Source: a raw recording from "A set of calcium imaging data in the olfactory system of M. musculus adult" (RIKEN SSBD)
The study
Two-photon GCaMP imaging in living adult mice at several levels of the olfactory system (sensory neuron cell bodies, their axon terminals in olfactory bulb glomeruli, mitral/tufted cells), comparing activity during nasal airflow and during odors at several dilutions.

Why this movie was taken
It is one of many odor recordings, here carvone 1:1000 (dilution inferred from the file name), in a tracheotomized mouse. GCaMP3 (brighter when calcium rises) is inferred to be in mitral/tufted cells, imaged at their dendrites in glomeruli. Artificial sniffing, one cycle per 0.6 s, is also inferred. Both panels show the same 509 x 509 µm field. Left: gray fluorescence. Right: dF/F against the mean of 48-53 s; black no change, red to yellow to white increasing, blue to cyan decreasing. There are 88 frames, 0.429 s apart (3-frame running mean), from 39.9 to 77.3 s of an 81 s recording. Odor onset was not recorded; about 55 s is an estimate from signal timing in sampled trials of the series, and offset is unknown. No motion or bleaching correction; single sniffs cannot be resolved, and fast flicker or banding may be aliasing.

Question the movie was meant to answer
Does fluorescence change around the time of the odor, and if so where, in which direction and for how long?

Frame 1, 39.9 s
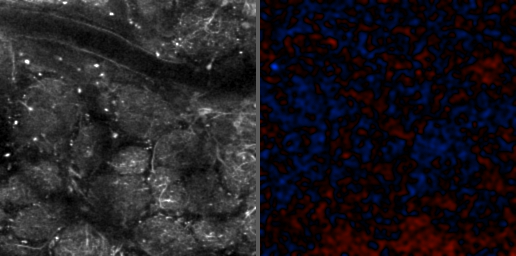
Mitral and tufted cells, the bulb's output neurons, are near rest here, before the estimated odor time. Their apical dendrites branch into tufts inside glomeruli, the rounded, finely textured territories packed across the field. A few thick bright processes running between or into these are probably primary dendrites, and the broad dark band is a surface blood vessel, which carries no GCaMP. From other work, each glomerulus collects axons from sensory neurons expressing one odorant receptor. Those axons release glutamate onto the tufts, while periglomerular and short-axon cells restrain both partners. Depolarization admits calcium, so GCaMP3 reports excitation as brightening; suppression can appear only as dimming from ongoing activity.

Carvone should therefore recruit the glomeruli whose receptors bind it and perhaps inhibit others. Airflow alone can also drive sensory neurons mechanically, so the resting tone probably includes a sniff-driven component.

At present no glomerulus stands out as strongly active. Relative to the 48-53 s reference, calcium signal is faintly higher across the lowest glomeruli and faintly lower in a mid-field patch to the right, amid speckled noise. These small offsets could be slow drift in spontaneous or airflow-driven activity, but bleaching, slight movement or scan-related aliasing could produce them too.

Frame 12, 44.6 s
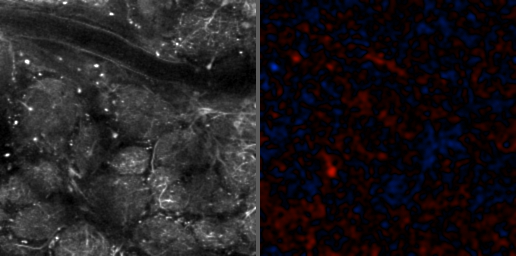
The mitral and tufted cells remain near rest, with no glomerulus building a sustained response. Their tufts show only small, brief fluctuations: around 40.8 s calcium signal rises about 5% over several central and right-hand glomeruli and is largely gone by 41.6 s, and a weaker version reappears near 43.8 s. Weak spontaneous or airflow-driven input shared by neighbouring glomeruli could do this, sampled too slowly to show single sniffs; the swings are only slightly larger than frame-to-frame flicker.

The faint elevation across the lowest glomeruli persists but weakens from about 7% to 2%, while the mid-field patch to the right stays slightly low on most frames. This fits slow drift in tone or bleaching better than discrete inhibition.

At 44.6 s a small spot brightens at the short processes between glomeruli in the left half. A brief calcium transient in one dendrite is the likeliest cause: a faint streak appears along the vessel's edge at the same moment, but the tissue itself is not measurably displaced.

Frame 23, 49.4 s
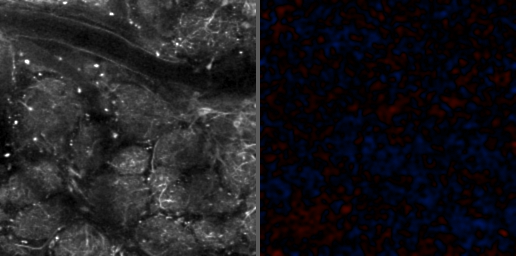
The mitral and tufted cells are still near rest, but their tufts fluctuate with glomerulus-by-glomerulus structure. The small oval glomerulus in mid-field brightens by a few percent at 45.5, 46.8 and 48.5 s and falls back between, and the right-hand group rises and falls with it. The roughly 1.5 s spacing is what a 0.6 s sniff looks like when aliased at this frame rate, so this is probably airflow-driven tone rather than a slow rhythm of its own. On the lower left, calcium signal is faintly raised in one group of glomeruli at 47.6-48.5 s, then mainly in the glomerulus just below at 49.4 s, suggesting weak, local spontaneous drive.

Two smaller sites act alone. The bright spot at the short interglomerular processes peaks near 45.1-45.5 s, about 20% above reference, and is gone by 47.2 s, outlasting the streak at the vessel edge, as a dendritic transient would. A patch in the upper right of the large glomerulus below the oval rises briefly at 47.2 s, perhaps a few cells firing together.

The earlier elevation across the lowest glomeruli has largely faded, partly because this frame lies inside the reference window. No sustained response has begun.

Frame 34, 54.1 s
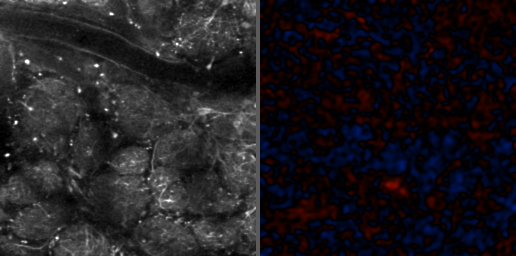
Part of one glomerulus, the large one just below the small oval glomerulus, produces a distinct local calcium transient, stronger and longer than its brief rise at 47.2 s. Its upper right portion brightens faintly at 52.4 s, reaches about 13% by 53.2-53.7 s and is still raised, though weaker, at 54.1 s. A second spot at its lower margin rises alongside but has faded by 54.1 s. Because most of the tuft territory stays near baseline, a burst in one or a few mitral or tufted cells is likelier than glutamate release across the whole glomerulus. The two spots could be branches of one cell, but no connection is visible. The tissue is not measurably displaced here, so movement is a poor explanation for so localized and lasting a rise.

This could be spontaneous or airflow-driven firing, or an early odor response, since the onset estimate is loose. Elsewhere, a faint widespread rise at 50.2 s quickly fades, and the lower left glomeruli are weakly raised again at 54.1 s. No broad odor response is evident.

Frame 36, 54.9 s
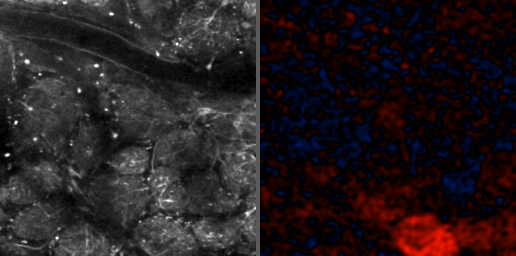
The mitral and tufted cells of one glomerulus at the lower edge of the field are now excited together, and this is probably the start of the odor response. Their tufts were at baseline at 54.5 s, but by 54.9 s calcium has risen across the whole visible territory, with a sharp stop at its upper border. That pattern fits sensory axons, all carrying one carvone-sensitive receptor, releasing glutamate onto every tuft at once.

The neighbour to the right and the lower part of the large glomerulus beneath the small oval one rise more weakly, through weaker input or out-of-focus light. If each frame is scanned downward, the lowest glomeruli are sampled latest, so their lead could be partly timing.

The dark glomerulus on the right stays low, but it was already dim, so odor-driven inhibition is not shown. The earlier local spot had nearly faded by 54.5 s, making it likelier a separate, spontaneous or airflow-driven burst.

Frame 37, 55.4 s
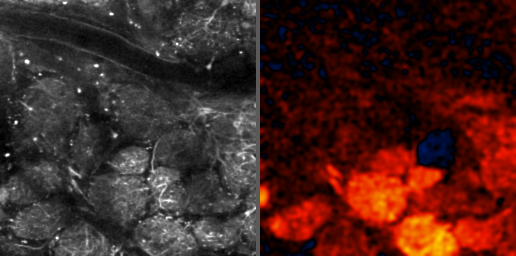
The odor response is now broad and patterned: within one frame, the mitral and tufted cells of several glomeruli are excited together while those of one glomerulus are suppressed. Calcium rises most at the lower edge (about 50%), in a small territory cut off by the left edge of the field, throughout the large glomerulus below the small oval one, and in the upper part of the one holding the curled dendrite; the oval glomerulus and the lower-left and right-hand groups rise about half as much. Graded receptor affinity for carvone probably sets these strengths. Glomeruli near the vessel change little. The short interglomerular processes also brighten, too strongly for movement, so their dendrites are probably active.

The glomerulus just above the curled dendrite was near baseline at 54.9 s; its tufts now dim by about 4% up to a sharp border. Periglomerular or short-axon inhibition could do this, as could loss of airflow-driven sensory input; in one study, calcium suppression in these cells was nearly always accompanied by less glutamate reaching them (PMC8059884). Surrounding glow may mask part of the drop.

The dark glomerulus I considered for inhibition now rises weakly, so it is not the suppressed one. The lower-edge lead was at most brief, and scan timing plus frame averaging could explain it.

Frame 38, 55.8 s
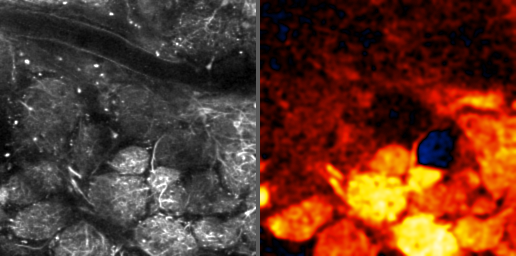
The odor response is still growing: mitral and tufted cells in nearly every glomerulus already recruited gain calcium together, most of them roughly doubling in one frame. The lower-edge glomerulus, the small left-edge territory, the large one below the oval and the upper part of the one with the curled dendrite remain strongest, at about 85-100%, so rank order mostly holds, as expected if receptor affinity sets it. The glomerulus at the lower left edge, among the weakest at 55.4 s, now joins clearly; it grows only slightly faster than its neighbours, so weaker rather than later input is enough to explain it. Running-mean smoothing and GCaMP3's slow rise could stretch an abrupt onset into this ramp.

Excitation also reaches processes outside the tufts: fibres just below the vessel on the right brighten, as does the thick process skirting the suppressed glomerulus, probably a primary dendrite of the active glomerulus beneath it.

The suppressed glomerulus deepens only from about -4% to -6%, far less than its neighbours gain, either because it had little resting calcium to lose or because added glow hides further loss. The large glomerulus above the oval stays near baseline: unresponsive, or weakly inhibited beneath that glow.

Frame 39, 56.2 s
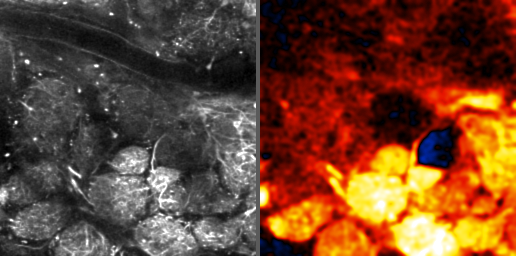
Carvone-driven excitation is still building: mitral and tufted cells in the recruited glomeruli gain more calcium without the map changing. The lower-edge glomerulus and the large one below the oval remain strongest, while the oval glomerulus and the right-hand group also climb clearly. Repeated sniffs probably keep delivering glutamate before calcium clears, though GCaMP3's slow rise and the running mean also prolong the climb.

A weak rise now spreads over the upper-left glomeruli and tissue toward the vessel. It follows no glomerular borders and reaches the unlabelled vessel, so scattered or out-of-focus light probably contributes, alongside any weak true activity.

Against that rise, the large glomerulus above the oval stays flat, with small patches just below baseline, so its outline emerges. This strengthens the case for mild inhibition hidden by glow, but does not prove it. The clearly suppressed glomerulus holds its dimming with little change, so its suppression now outlasts the onset and persists as neighbouring excitation grows.

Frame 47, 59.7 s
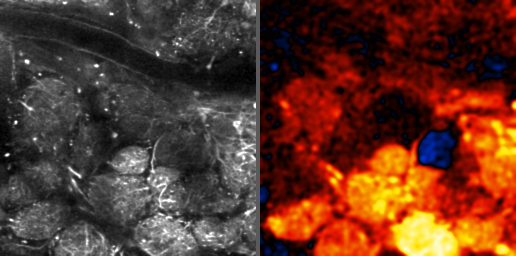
The carvone response has passed its peak and is slowly weakening. Mitral and tufted cells hold most of their calcium to about 56.7 s, then lose it gradually: by 59.7 s roughly half is gone around the curled dendrite and in fibres below the vessel, but only about a fifth in the lower-edge and oval glomeruli. Receptor adaptation, vesicle depletion in the sensory axons or growing periglomerular inhibition could explain this; in other recordings glutamate input to these cells more often adapts than grows (PMC8059884). A decline this slow suggests that input continues, though odor offset is unknown.

The small left-edge territory behaves differently: from about 118% at 56.2 s it falls to baseline by 58.8 s and to about -8% by 59.7 s. Strong adaptation or delayed inhibition probably cuts it off.

Two glomeruli run later. The lower-left one peaks at 57.5-58.0 s, and the large upper-left one, its outline clear by 57.5 s, holds a weak plateau of about 23% to 58.8 s, then eases. So part of the rise I attributed to glow was real.

The suppressed glomerulus deepens from about -6% to -10%, making lasting inhibition or lost airflow drive likelier than an onset effect. The one above the oval stays level as the glow recedes, weakening the case for hidden inhibition.

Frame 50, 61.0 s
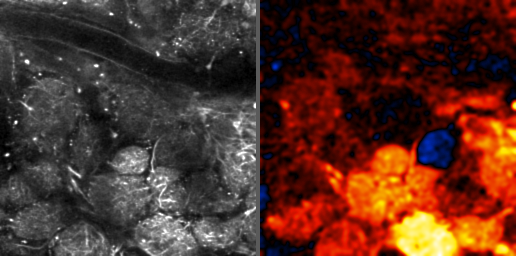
The carvone response is now fading at different rates in different glomeruli. Mitral and tufted cells of the lower-left glomerulus, which peaked later than most, lose calcium fastest: their rise drops from about 46% at 59.7 s to 33% by 60.1 s and 26% at 61.0 s, and the glomerulus at the lower left edge fades alongside. The large upper-left glomerulus also weakens, and the large one below the oval loses about a sixth of its remaining rise. The oval glomerulus barely changes, and the lower-edge one stays strongly active, above 95%.

Because calcium and GCaMP3 should clear within a second or so, the lower-edge tufts are probably still being driven. The faster-fading glomeruli may differ in receptor adaptation, in how near their input lies to threshold, or in local inhibition; initial strength alone does not sort them.

The suppressed glomerulus keeps its full dimming, so its inhibition or lost airflow drive does not track the weakening of these neighbours. More specks fall below baseline in the glomerulus above the oval, but its average stays at baseline and similar specks appear over the unlabelled vessel, so they reflect receding glow or noise rather than new inhibition.

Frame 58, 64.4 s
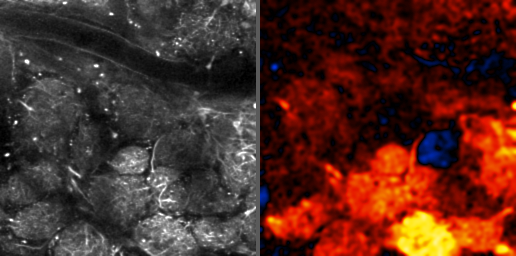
The lower-left glomerulus regains calcium while most of the carvone response keeps fading. Its mitral and tufted cells are weakest around 62.3-62.7 s, at about 21%, then rise from 63.1 s to about 36% at 64.0 s, most strongly at the glomerulus's left end. Slow fluctuation in local drive, or relief from periglomerular inhibition, is likely; this area also fluctuated weakly before the odor. The bright processes nearby rise far less, so a general shift in position or focus is a poor explanation.

Meanwhile the large glomerulus below the oval, the oval and the lower-edge one all lose about a fifth to a quarter of their remaining rise, so adaptation or inhibition now acts on the strongest glomerulus too. At about 85% it is still clearly driven, and its sensory input has probably not ended. The oval, lower-edge and right-hand glomeruli ripple together about every 1.5 s on this decline, as aliased sniffs would, suggesting that each breath still delivers odor. The upper-left glomerulus holds at roughly half its peak, and the one beyond the vessel is weakly raised, by about 8%.

The suppressed glomerulus stays low, at -8 to -10%. Small patches inside it look shallower at 64.0-64.4 s, but within its normal flicker.

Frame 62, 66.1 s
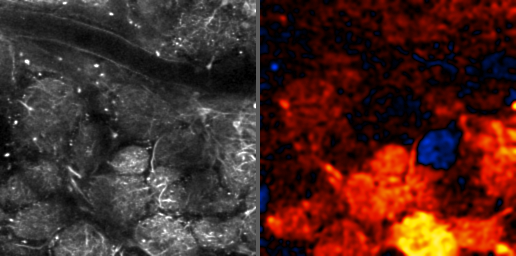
The suppressed glomerulus is not recovering: its mitral and tufted cells stay low, and the dimming is more uniform at 66.1 s, at about -10%, than at 64.4 s. Suppression has now lasted over 10 s, so steady inhibition or a sustained loss of airflow-driven input probably holds it.

The lower-left glomerulus loses its regained calcium from about 65.3 s, so its rebound was a fluctuation of roughly two seconds, probably in local drive or inhibition, on top of the decline. The dim right-hand glomerulus below the suppressed one also drifts almost to baseline. The lower-edge glomerulus remains strongly active, and the oval and its large neighbour fade only slightly, so carvone input probably continues.

In the glomerulus above the oval, faint below-baseline specks are more numerous from 65.3 s, but its average stays within about 1% of rest and the vessel shows deeper specks. These cells are best described as unresponsive rather than weakly inhibited.

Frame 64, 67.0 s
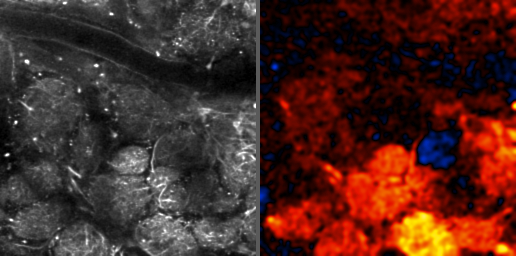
The carvone response is close to a plateau in most glomeruli: mitral and tufted cells of the oval glomerulus and its large neighbour hold about 40% above rest with no loss beyond flicker, as does the right-hand group. GCaMP3 should clear within a second or so of silence, so sensory axons are probably still driving these tufts, with adaptation or inhibition roughly balanced against continuing input. The lower-edge glomerulus is still the most active, but it slips from about 76% to 67% by 67.0 s. This could be ordinary ripple, continuing adaptation or the first sign of falling input, since a downward scan would sample it last.

The glomerulus above the oval stays at baseline, its scattered low specks no deeper than those over the unlabelled vessel.

The suppressed glomerulus stays clearly low, at about -8%. Its dimmed area is slightly smaller and more ragged at its lower right margin by 67.0 s, but within the range of its earlier fluctuations, so this is not evidence that inhibition is lifting or airflow drive returning.

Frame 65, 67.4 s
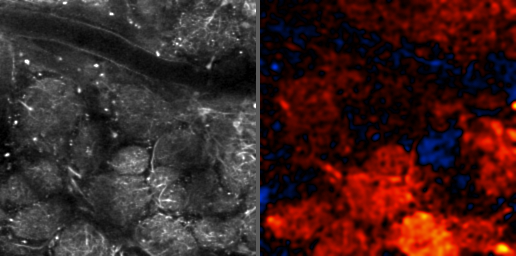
The carvone response is probably starting to switch off. Within one frame, mitral and tufted cells lose calcium together in the lower-edge glomerulus, the oval one, its large neighbour and the right-hand group, ending the plateau. The lower-edge glomerulus falls from about 67% to 40%, much faster than its earlier gradual decline, while the oval drops proportionally more than its large neighbour. The thick dendrite beside the suppressed glomerulus dims too.

A fall shared by glomeruli with different receptors and different earlier decay rates points to a common cause, most likely less carvone reaching the nose and therefore less glutamate from the sensory axons, rather than adaptation in each. Offset was not recorded, and one step could still be a fluctuation, though the tissue has not shifted measurably.

The glomerulus beyond the vessel goes the other way, edging up to about 11%.

The suppressed glomerulus stays low and does not recover. The specks newly below baseline around it and over the unlabelled vessel fit receding glow or noise better than spreading inhibition.

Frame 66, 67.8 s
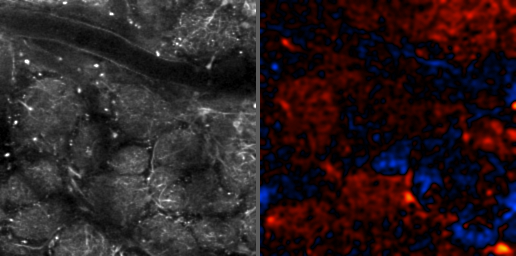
The carvone response now collapses, which supports odor offset: mitral and tufted cells of the lower-edge glomerulus, still about 40% above rest one frame ago, drop to baseline, and the right-hand group keeps only patches of raised calcium. So fast a loss, even smoothed by the running mean, suggests that glutamate release onto these tufts has largely stopped. The large glomerulus below the oval, the lower-left one and the upper-left one still hold a modest rise of 8-9%.

Several glomeruli overshoot. The oval one falls below its pre-odor level, with a sharp border against its still-active neighbour, as do the upper part of the one with the curled dendrite and the one right of the lower-edge glomerulus. Outlasting periglomerular inhibition or adapted sensory axons could remove their resting, probably airflow-driven tone; bleaching or drift would not respect such borders.

The suppressed glomerulus meanwhile returns nearly to baseline, from about -7% to -2%, and brightens in raw fluorescence. Its release as excitation ends elsewhere suggests odor-dependent suppression, though one frame cannot show that it lasts.

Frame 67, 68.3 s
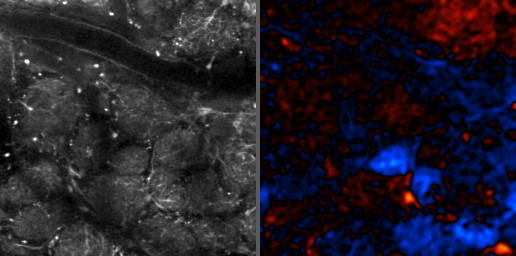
The carvone-excited glomeruli keep losing calcium after the collapse, and several now fall well below their pre-odor level. The undershoot deepens to 20-25% across the oval glomerulus, the upper part of the one with the curled dendrite and the one right of the lower-edge glomerulus; the lower-edge glomerulus itself now crosses below baseline, and the right-hand group loses its last patches. Mitral and tufted cells here are probably quieter than at rest, through lingering periglomerular inhibition or adapted sensory axons that no longer supply airflow-driven tone. The running mean probably makes this descent look slower than it is.

The large glomerulus below the oval fades to a patchy remnant, except for a bright spot at its dendritic margin, still about 50% above rest. A second bright process in the lower right corner also outlasts the odor. Both dendrites probably stay active, or clear calcium more slowly, while the tufts around them fall quiet.

The suppressed glomerulus stays near baseline, strengthening the case that its suppression was odor-dependent. The one above the oval is faintly raised. The one beyond the vessel, at about 12%, had been rising weakly during the odor, so a slow or late response suits it better than release from inhibition.

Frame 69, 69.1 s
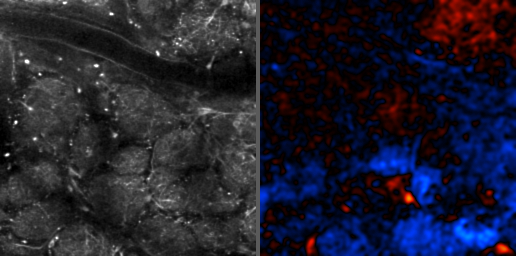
The undershoot after the carvone response is now spreading, while the first glomerulus to show it is already recovering. Mitral and tufted cells of the oval glomerulus hold their low calcium to 68.7 s, then regain part of it by 69.1 s, visible also as brighter raw fluorescence. Those with the curled dendrite stay low, and the lowest glomeruli, the right-hand group and a left-hand group sink further. The thick dendrite beside the formerly suppressed glomerulus dims too. Local inhibition or recovery of airflow-driven input probably ends sooner in the oval.

The remnant in the large glomerulus below the oval shrinks to its upper right part, where the main pre-odor transient occurred, and to the separate bright spot at its margin. The same few upper-right cells could be firing again. The tissue has shifted by less than half a micrometre, far too little to create signals of this size at either site, although a brightening crescent at a lower glomerular border remains ambiguous.

The formerly suppressed glomerulus stays near baseline, and the one beyond the vessel remains raised, so both changes outlast flicker.

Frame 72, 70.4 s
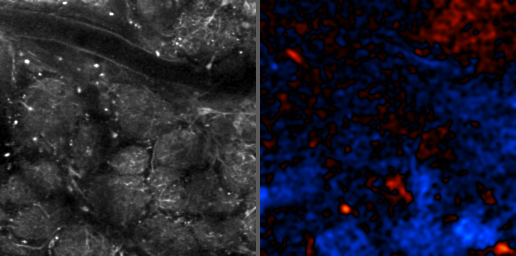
The mitral and tufted cells are returning toward rest at different rates. The oval glomerulus regains about three quarters of its lost calcium by 69.6 s and is within about 5% of rest at 70.4 s, so its undershoot is already mostly over. The one with the curled dendrite eases only slightly, and the lowest glomeruli stay clearly low, at about -15%. Periglomerular inhibition or adaptation of airflow-driven input probably lasts longer there, although bleaching or drift may contribute.

The formerly suppressed glomerulus rises faintly above baseline across most of its territory at 69.6 s, to about 4%, then shrinks to patches by 70.4 s. This could be a small rebound as inhibition lifts, but it barely exceeds the background fluctuation. The faint rise above the oval also fades, weakening the case for lasting release there; the glomerulus beyond the vessel remains raised.

In the large glomerulus below the oval, the marginal spot fades while the upper right part holds at about 15%, favouring continued activity in a few cells. A spot near the short interglomerular processes brightens by 70.0 s, perhaps through brief dendritic calcium. A streak below the vessel appears at the same time; the tissue has not shifted enough to produce it.

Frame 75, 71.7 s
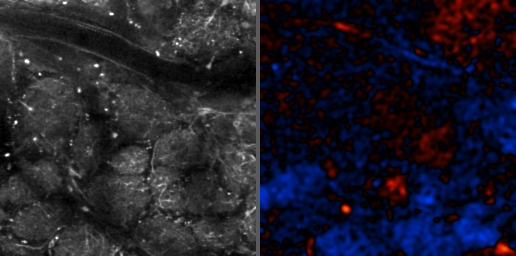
The formerly suppressed glomerulus now shows a modest rebound. By 70.9 s its mitral and tufted cells gain calcium across most of their territory, reaching about 7% at 71.3 s, bounded by the glomerular outline, before it weakens slightly by 71.7 s. I undersold this at 70.4 s: the rise returned with a matching border, so background fluctuation is less likely. Its return after roughly 1.5 s resembles an aliased sniff. Lifted periglomerular inhibition, or sensory axons and tufts rested during carvone and now answering airflow more strongly, could produce it.

The oval glomerulus is back at rest by 70.9-71.3 s, about three seconds after its undershoot began. The undershoot eases with the curled dendrite and in the glomerulus right of the lower-edge one. The thick dendrite's dimming is also gone by 71.3 s, as lingering inhibition or adaptation probably wears off. The left-hand group stays low, so recovery remains uneven.

A few cells in the upper right of the large glomerulus below the oval probably stay active. The streak below the vessel vanishes as another appears along the vessel wall. Each lasts only three frames, the footprint one scan leaves in the running mean, so something passing through is likelier than dendritic calcium.

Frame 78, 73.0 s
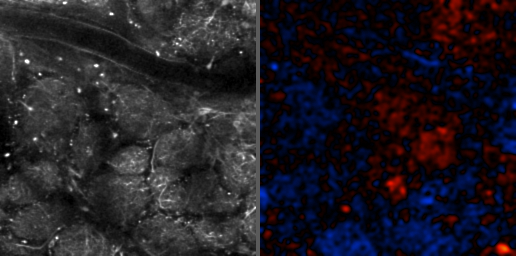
The formerly suppressed glomerulus strengthens its rebound instead of settling at rest. Its mitral and tufted cells gain calcium through 72.1 s, fill most of their glomerular outline by 72.6 s and hold that level at 73.0 s, so the weakening I noted at 71.7 s was only a fluctuation. More than four seconds after the collapse, a gradual rise like this is probably restored airflow-driven input meeting rested axons or lifted periglomerular inhibition; slow drift is less likely to respect that border.

The glomerulus above the oval rises again, more weakly, reviving the possibility of a small release there, though glow from its neighbour could contribute.

The undershoot meanwhile eases, clearly by 72.6 s in the left-hand and right-hand groups and partly in the lowest glomeruli, as lingering inhibition or adaptation probably wears off. The large upper-left glomerulus instead dips faintly at 73.0 s, which argues against a uniform brightness shift but is only one frame. The few cells in the large glomerulus below the oval remain active.

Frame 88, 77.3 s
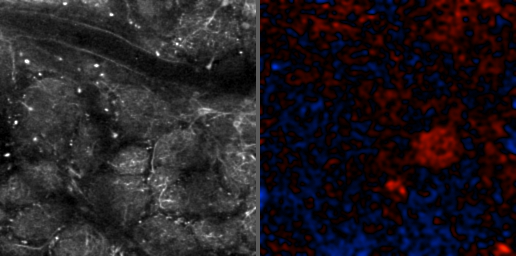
The formerly suppressed glomerulus is fluctuating above rest rather than rebounding steadily. Its mitral and tufted cells lose calcium after 74.3 s, rise again near 75.6 s, are close to baseline by 76.4 s, then brighten across the whole territory by 77.3 s, to about 13% and with a sharp glomerular border. This weakens my picture at 73.0 s of a gradually strengthening rebound. The peaks fall roughly 1.5 s apart, as aliased sniffs did before the odor, so the tufts are probably following airflow again, perhaps more strongly after release from inhibition. A faint rise also covers the vessel in the last frame, so a few percent of that final peak may not be neural.

The weaker rise above the oval fades to patches, so release there remains unproven, and the upper-left dip does not strengthen. The glomerulus beyond the vessel stays weakly raised, at about 6%.

The lowest glomeruli stay below baseline through 75.2 s, then ease by 77.3 s without fully recovering, so their undershoot outlasts the odor response by more than nine seconds; bleaching may contribute. The few cells in the large glomerulus below the oval remain about 15% above rest and are probably still active.

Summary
Sensory axons carrying one receptor type drive the mitral and tufted cell tufts of a glomerulus, while local interneurons restrain them. GCaMP3 in the tufts reports the net result. From 39.9 to 54.5 s many tufts fluctuated weakly about every 1.5 s, as aliased 0.6 s sniffs would, so their tone is probably airflow-driven. At 54.9 s the lower-edge glomerulus became active. By 55.4 s several glomeruli were excited while the one above the curled dendrite was suppressed. Excitation peaked near 56-57 s, at about 130% at the lower edge, then declined at different rates: a small left-edge territory fell below rest by 59.7 s, the lower-left glomerulus rebounded briefly around 63-65 s, the weak upper-left one held about half its peak, and the lower-edge one stayed strongest, though at half its peak by 67.0 s. Calcium then fell together at 67.4-67.8 s, probably because carvone ended. By 68.3 s several excited glomeruli had dropped below rest. The oval one recovered by about 71 s, and the lowest remained slightly low at 77.3 s. The suppressed glomerulus, down to about -10%, returned to baseline at 67.8 s and later rose intermittently above it.

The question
The movie answers where, in which direction and for how long fluorescence changed, but only partly whether carvone caused it. Fluorescence rose in many glomeruli in the lower half and right side of the field, most strongly at the lower edge and below the oval (55.4 s), and still strongly at 64.4 s. It fell in one sharply bounded glomerulus over the same period. Both changes lasted about 12-13 s, from 54.9-55.4 s to 67.4-67.8 s. Some excited glomeruli then undershot (68.3 s), and most had returned near rest by 77.3 s. Two other carvone recordings of this field show the same map, signs, onset and offset to within a frame or so, so the response is stimulus-locked; without a blank trial or recorded odor timing, carvone itself is not isolated from other stimulus-linked events. Tissue movement stayed near or below half a micrometre, too small for the main changes.

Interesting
1. One glomerulus was suppressed throughout the response, then repeatedly rose above rest (70.9-74.3 s and 77.3 s). Its sniff-like ripple shrank during the odor and grew afterward, and both repeats show the same, which fits lost and then restored airflow-driven input; lateral inhibition remains possible. In one study, calcium suppression in these cells nearly always came with reduced glutamate (PMC8059884). I am confident of the suppression and fairly confident of the rebound. Trials with and without airflow, imaging its sensory axons, and blocking GABA receptors would separate the causes.

2. The undershoot lasted about three seconds in the oval glomerulus but more than nine in the lowest ones. Recovery from inhibition or sensory adaptation may differ between glomeruli. Resting fluorescence of the lowest ones is similar again at the start of the other recordings, so permanent bleaching is unlikely to explain most of it. Blank trials, varied odor durations and axon imaging would test this.

3. Part of the large glomerulus below the oval was active before the odor (52.4-54.1 s), and a similar region stayed about 15% raised afterward, to 77.3 s. The later rise recurs at the same place in both repeats, so it is probably a lasting aftereffect of the stimulus in a few cells, not chance independent firing; the pre-odor burst may be spontaneous. Imaging sparsely labelled cells and tracing their dendrites would test whether sister cells diverge.

